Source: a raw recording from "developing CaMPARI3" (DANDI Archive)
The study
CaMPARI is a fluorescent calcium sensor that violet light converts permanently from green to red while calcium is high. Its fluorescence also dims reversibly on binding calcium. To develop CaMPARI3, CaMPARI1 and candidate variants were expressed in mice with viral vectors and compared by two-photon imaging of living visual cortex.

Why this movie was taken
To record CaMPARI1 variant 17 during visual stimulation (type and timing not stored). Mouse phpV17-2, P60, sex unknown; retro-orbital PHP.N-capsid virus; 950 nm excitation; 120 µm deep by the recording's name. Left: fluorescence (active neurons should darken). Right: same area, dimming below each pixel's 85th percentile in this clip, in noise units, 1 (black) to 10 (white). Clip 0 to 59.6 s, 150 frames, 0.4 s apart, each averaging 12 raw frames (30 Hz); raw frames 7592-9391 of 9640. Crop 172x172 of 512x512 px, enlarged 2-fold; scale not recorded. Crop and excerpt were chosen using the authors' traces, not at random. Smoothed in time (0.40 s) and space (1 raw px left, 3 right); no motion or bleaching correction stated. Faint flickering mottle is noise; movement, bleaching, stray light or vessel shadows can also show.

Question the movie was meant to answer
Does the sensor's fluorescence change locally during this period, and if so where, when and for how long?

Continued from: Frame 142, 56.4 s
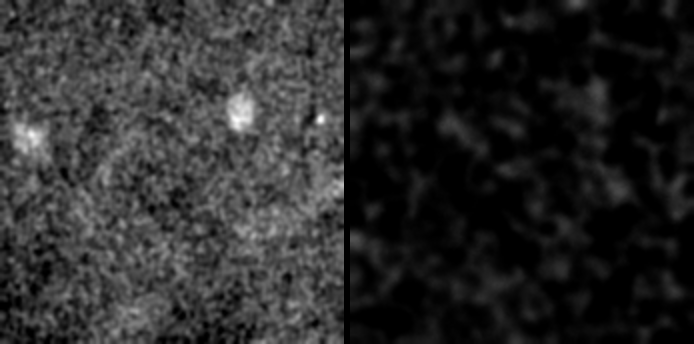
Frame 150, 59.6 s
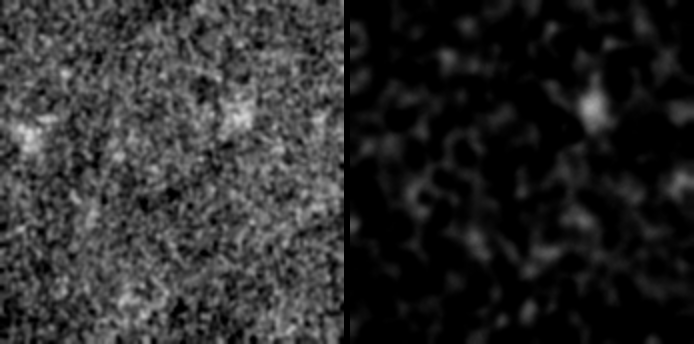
The brighter cell dims strongly after the seventh broad loss, as it did near 8.8, 25 and 43 s. A patch over its upper part at 56.8 s covers the soma by 57.2 s, when the cell is about 12% below its 54.8 s level against about 3% for the neuropil. A burst of firing could load this soma with calcium, and the partial recovery to 58.4 s fits its extrusion. The left cell falls by about 6%, its patch staying within the mottle, and the small bright spot stays bright through 57.6 s.

The soma then dims again at 58.8 to 59.6 s. Here the spot almost vanishes and the field-edge patch dims, while the neuropil changes little. A local depth shift near this edge is therefore as likely as a second burst, and the clip ends before recovery; the noisier last frame adds uncertainty.

Over the minute, every broad loss brings a fall in the brighter cell larger than in the tissue around it, strongest at about 25 s and weakest after 48 s. Stimulus-linked calcium entry is the likeliest explanation for this excess, but the missing stimulus log and the lack of a calcium-insensitive reference leave it unproven.

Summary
In the mouse visual cortex, firing opens voltage-gated channels. Calcium enters and binds the sensor, which dims; pumps and exchangers then remove calcium and fluorescence returns. Two putative somata stood out from the neuropil. The tissue lost 2 to 3% of its fluorescence broadly, with troughs near 8.4, 17.2, 25.2, 32.4, 41.2, 49.2 and 56.8 s, recovering between losses. A smaller, unscheduled loss came at 30.0 s.

The brighter cell fell with every one of these losses, by about 5 to 14%, and always more than its surroundings. It reached its trough up to 2 s after the neuropil and often recovered later. Its largest dips had troughs at 8.8, 25.2, 43.2 and 57.2 s; those at 17.6 and 34.0 s were smaller and that at 50.0 s was weakest. The left cell also dipped, by up to 9%, most clearly at 8.4, 26.4 and 32.4 s, and not always in step with the brighter cell.

The field stayed aligned to within about half a recorded pixel, and distant structures did not change shape together beyond the grain. Small depth shifts remain possible, especially at 58.8 to 59.6 s, but do not explain the repeated dips well.

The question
Yes for the fluorescence; only in part for its cause. Fluorescence falls locally and repeatedly at the brighter cell, for about 2 to 5 s each time. The strongest case begins at about 24 s, is deepest at 25.2 s and is half recovered by 27.6 s; the neuropil fell too, but by under 3%, and the left cell followed about a second later. The 43.6 s frame shows a later soma-sized patch. At 12.0 s this cell is bright, with little dimming; at 32.0 s it is fading with the neuropil, without a patch of its own. The 59.6 s patch is strong, but the small bright spot and field-edge patch dim too, and recovery was not recorded. Calcium entry is the likeliest cause of the excess dimming, but the movie alone does not prove it, nor a link to visual stimulation, because stimulus times are missing.

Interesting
1. The broad losses recur about every 8.1 s. Published CaMPARI1 recordings used gratings of 4 s with 4 or 8 s of grey (PMC9871923), and four of five other recordings of this dataset dim at a similar point of an assumed 8 s cycle counted from recording start. An external timer is therefore much likelier than spontaneous vessel dilation. Whether neuropil calcium or blood flow carries the effect is open, because gratings also dim calcium-insensitive GFP (PMC12119086). Recover the stimulus log, and image such a fluorophore and vessel diameter together.

2. The brighter cell's excess dimming alternates, larger at the first, third, fifth and seventh losses and smaller between. If grating direction stepped in order, orientation preference could produce this, but with seven losses such alternation would arise by chance about one time in nine. Confidence is low. Align all cycles of the full recording to direction, and confirm spikes by targeted electrical recording.

3. The two somata peak at different times: near 25 s the left cell lags by about a second, and at 32.4 s it leads. Independent neuronal responses explain this better than a shared loss of light. Confidence is moderate; local vessel shadows could still differ between cells, which a calcium-insensitive reference would reveal.

